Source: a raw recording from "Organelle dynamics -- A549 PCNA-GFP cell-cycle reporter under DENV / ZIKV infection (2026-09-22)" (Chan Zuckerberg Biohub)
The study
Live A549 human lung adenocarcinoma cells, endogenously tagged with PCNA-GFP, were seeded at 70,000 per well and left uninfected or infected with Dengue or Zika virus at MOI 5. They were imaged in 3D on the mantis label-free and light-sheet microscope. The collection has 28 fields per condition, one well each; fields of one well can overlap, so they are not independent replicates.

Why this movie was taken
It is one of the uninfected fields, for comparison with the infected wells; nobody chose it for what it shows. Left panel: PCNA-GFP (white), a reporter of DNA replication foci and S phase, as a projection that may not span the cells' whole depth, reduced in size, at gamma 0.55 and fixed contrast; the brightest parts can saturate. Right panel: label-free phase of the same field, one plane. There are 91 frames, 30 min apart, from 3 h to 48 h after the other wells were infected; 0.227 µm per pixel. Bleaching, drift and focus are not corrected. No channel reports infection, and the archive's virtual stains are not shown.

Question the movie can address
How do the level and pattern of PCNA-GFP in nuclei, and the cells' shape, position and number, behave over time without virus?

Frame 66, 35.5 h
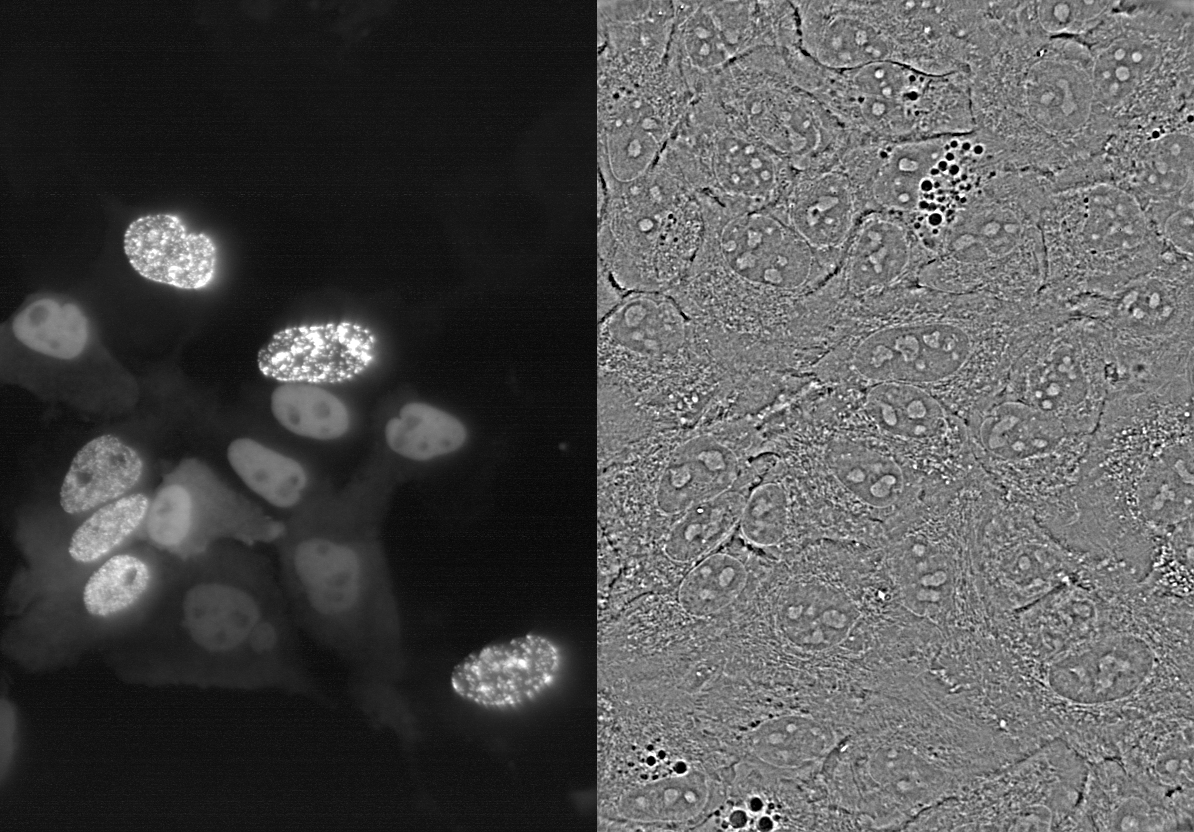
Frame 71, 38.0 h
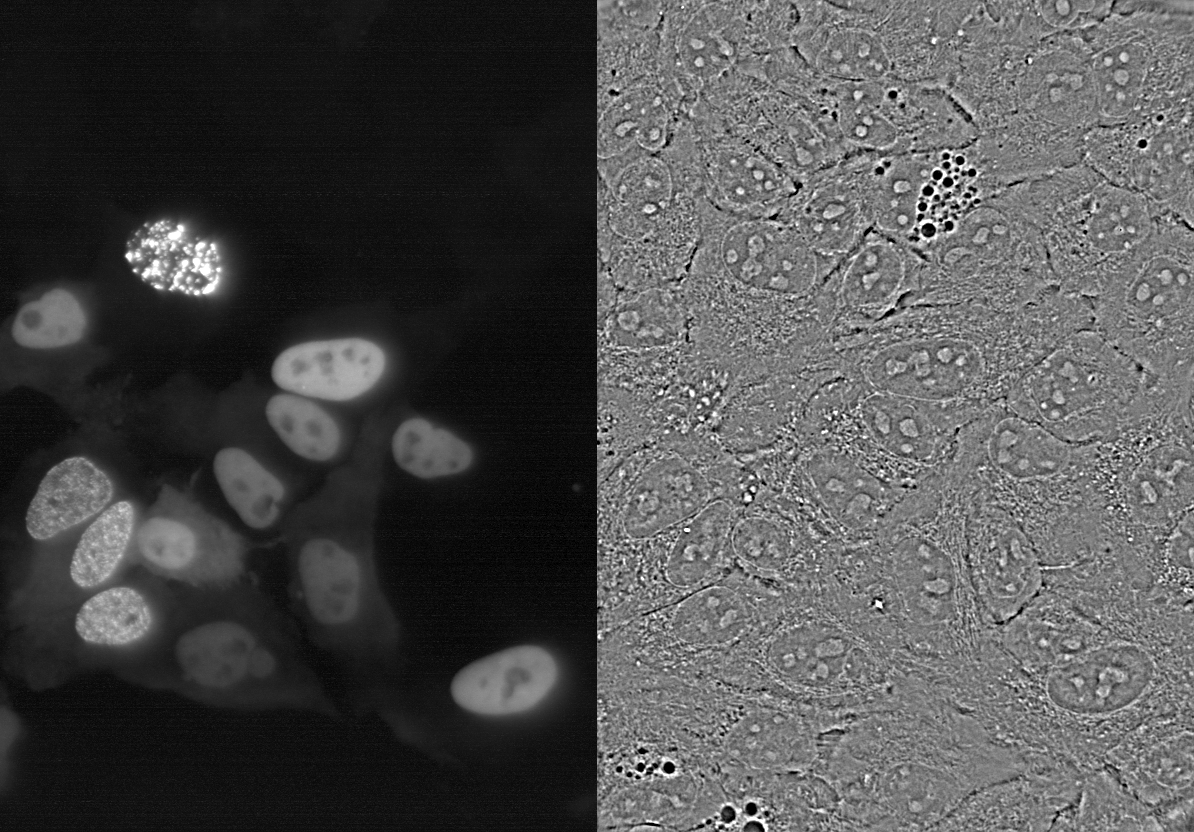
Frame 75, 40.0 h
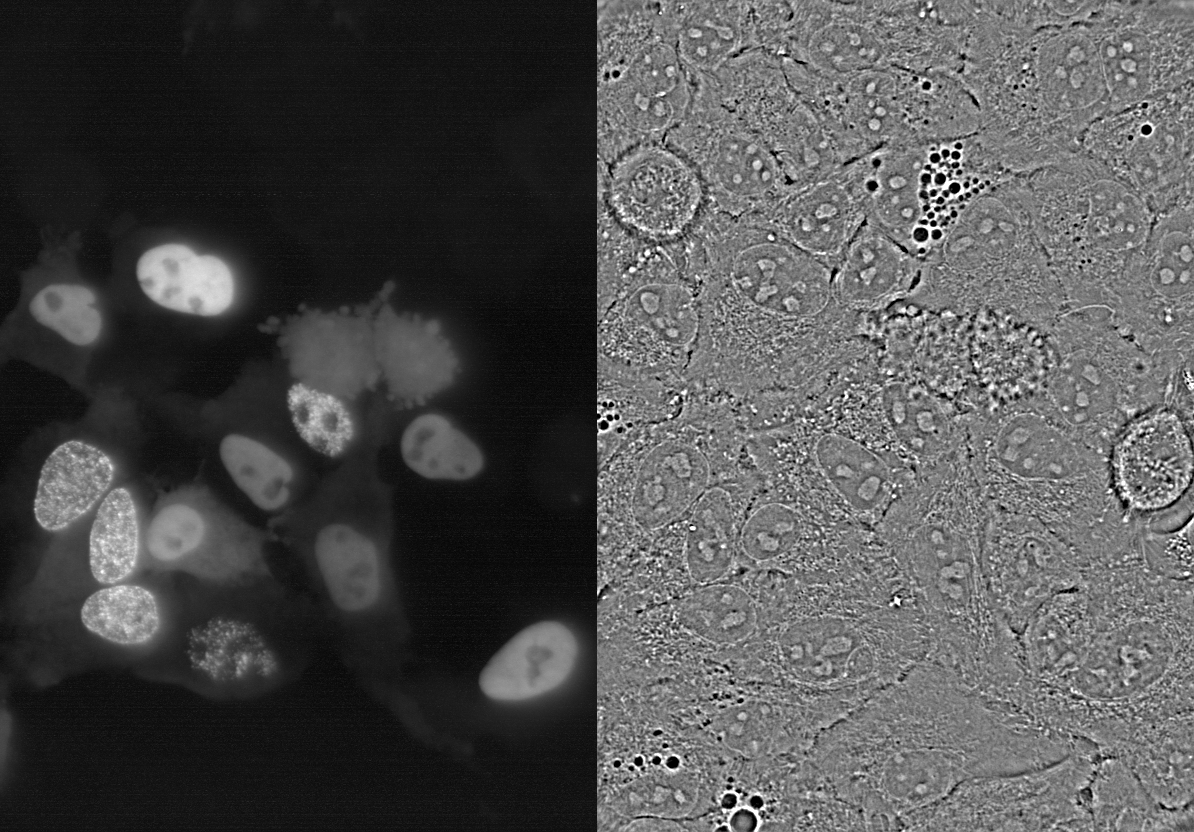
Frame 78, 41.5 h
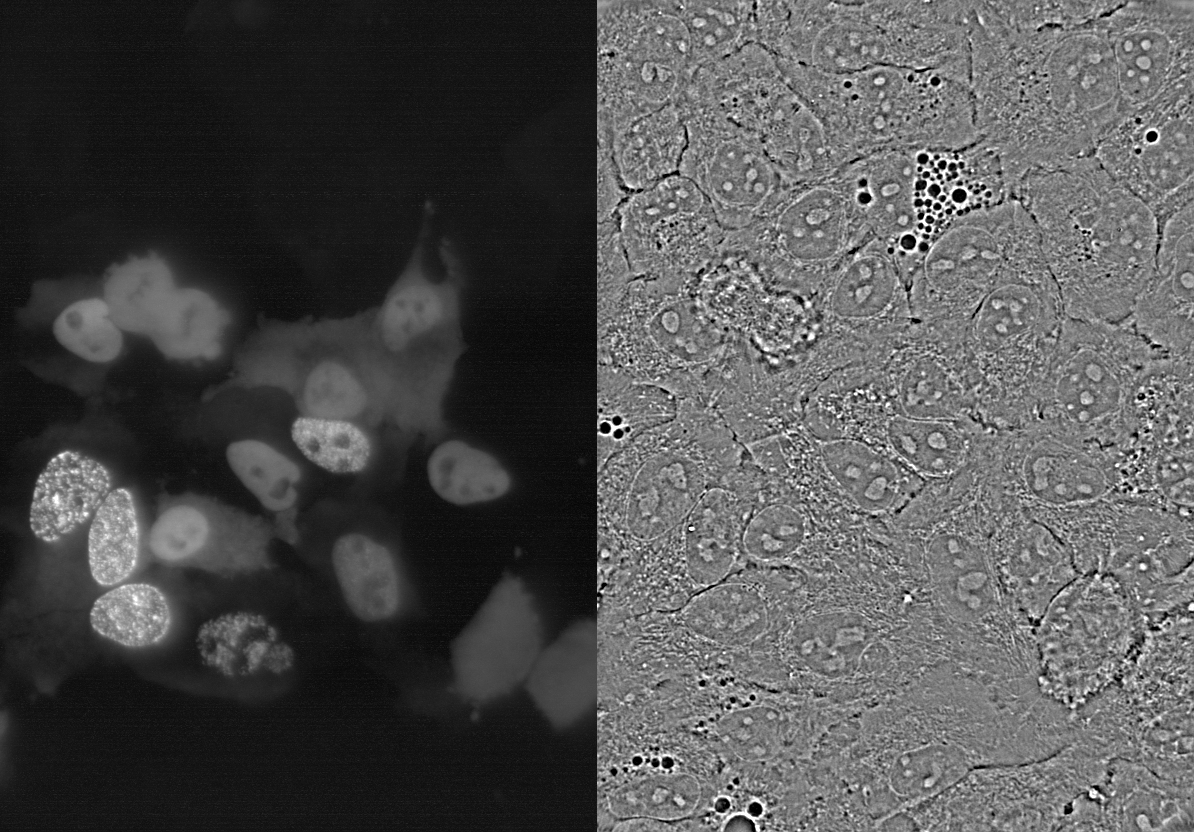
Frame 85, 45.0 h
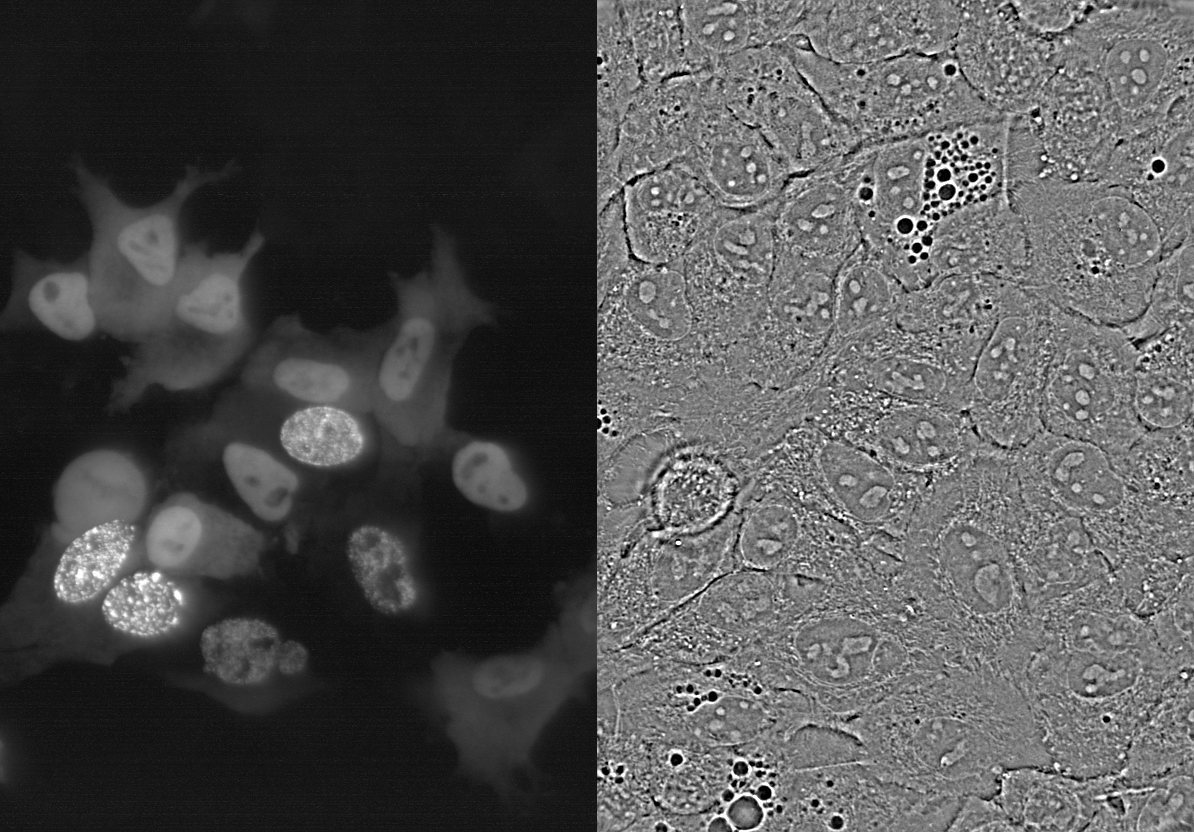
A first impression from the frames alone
A probable micronucleus imports PCNA and starts replicating in the same frame as its main nucleus. The small round PCNA-containing body is present from the first sight of the rebuilt nucleus at 34.0 h. It gains foci together with the main nucleus by 39.5 h, keeps them to 48 h, and is more clearly set apart by 42.5-45 h. Micronuclei are often described as poor at import and late or defective in replication, so a small body that keeps its PCNA and enters S on time, after a G1 of only about 6 h, would be a functional one. A thinly connected nuclear lobe would explain the shared timing more simply.

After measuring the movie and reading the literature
A probable micronucleus replicates alongside its main nucleus
In one uninfected lung cancer cell, a small extra body left beside the nucleus after division kept the replication protein PCNA and showed replication-type spots in the same half-hour as the main nucleus, whereas the sister cell's nucleus started about 2.5 hours later.

This is one body in one cell, and the decisive tests (raw depth, DNA or lamin marker, EdU) are not available. A depth projection can hide a thin neck and make touching bodies look joined or apart; it cannot easily create a shared 30-minute onset of foci. The excerpt ends before S phase does.

A large A549 nucleus that had carried replication foci until about 31 h rounded up at 33.0 h and divided by 33.5 h. One daughter was rebuilt with a small round PCNA-containing body beside its nucleus, already there at 34.0 h and in all 29 frames to 48 h. It was not seen to bud off in interphase, which suggests chromatin left out at mitosis (inference).

The body keeps PCNA: 0.62-0.89 of the main nucleus through G1, several-fold above cytoplasm. At 39.0 h neither compartment had foci; at 39.5 h both did, and this held for every disc size tried. I do not claim that the body led. The sister nucleus, born in the same division, gained foci only at 41.5-42.0 h. So onset followed the shared cell, in this single pair. Foci persisted in both compartments to 48 h.

Micronucleus or lobe? Phase shows a bright boundary between the two, higher than the body's interior in all 28 frames with printed values by median, though on only 58-100% of lines. PCNA is less helpful: it dips clearly across the gap in 14 of 29 frames, and along every line in only 2. From 40 to 42 h the body's PCNA fell from 0.95 to 0.54 of the main nucleus, which favours separate pools unless depth changed. Lobed nuclei are common in neighbouring fields. I put a separate, replicating micronucleus at about 68% and a lobe at about 27%. PCNA foci as a sign of replication is established practice, but DNA synthesis is untested here.

Other movies add little: in 1 of 5, satellites gained foci with their nucleus by eye, but later touched or merged with it.

The behaviour is known. Among 49 induced micronuclei imaged live with PCNA in RPE-1, most replicated poorly but about 40% had near-normal timing comparable to their primary nucleus (PMC6051344). The first reader's surprise rests on the defective majority. What remains is one spontaneous example in untreated, endogenously tagged cells with a sister-nucleus control. No paper accompanies the dataset.

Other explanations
1. Nuclear lobe joined by a thin neck out of the phase plane. For: always abutting; PCNA does not dip on every line in 27 of 29 frames; lobed nuclei are common in sister fields; shared nucleoplasm explains timing simply. Against: phase-bright boundary; body/main PCNA 0.95 to 0.54 in 2 h. A fold between lobes could also give a phase arc. About 27%.

2. Foci mark damage or repair rather than replication. Against: absent through G1, appear with the main nucleus's foci. No EdU. About 4% as the main cause.

3. Overlap with another nucleus, or spilled light. Against: own outline in both channels, moves with the cell for 14 h, own texture. About 1%.

4. For the fall in PCNA share only: a depth or projection effect as the cell changes shape, rather than early-replicating DNA finishing. Undecided.

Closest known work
Nearest, opened: PMC6051344 (J Cell Sci 2018): live PCNA-mCherry/H2B-GFP imaging of 49 drug-induced micronuclei in p53-depleted RPE-1. Most replicated little or not at all, but about 40% had near-normal timing comparable to their primary nucleus, usually slightly shorter. Same: PCNA foci in a micronucleus timed with its nucleus. Different: cell line, induced versus spontaneous, exogenous versus endogenous tag, and they had a DNA marker. Left as new: only a single untreated A549 example with the sister nucleus as timing control.

Okamoto 2012, 'DNA replication occurs in all lamina positive micronuclei, but never in lamina negative micronuclei' (not opened; title seen in reference lists).

PMC8605325 (opened in passages): micronuclei can replicate, sometimes delayed; large ones have more lamin B1 and pores.

PMC8080619 (review, opened in passages): delayed replication and defective import.

PMC8035210 (opened in passages): shows a micronucleated cell with PCNA foci; says most lack them.

PMC2851613 (opened in passages): micronuclei appear directly after mitosis from lagging chromatids or bridges.

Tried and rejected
Threshold/watershed outlines leaked into cytoplasm and neighbours, so they were replaced by hand-placed discs. Nucleus/cytoplasm ratios after 40 h were dropped (cytoplasm near zero). A lead of the body at 39.5 h was weakened by smaller discs and is not claimed. My earlier statement that PCNA dips between the bodies in many frames is narrowed to 14 of 29 by median and 2 of 29 on all lines. My earlier 'no visible nucleolus' is narrowed: there is a small phase-bright granule. The satellite measurement in C_2_0134 caught gaps and edges, so that case rests on the eye. Growth of the body is not read as DNA doubling: the main nucleus also enlarges (about 200 to 258 µm², brightness-dependent outline) and flattening was not measured.

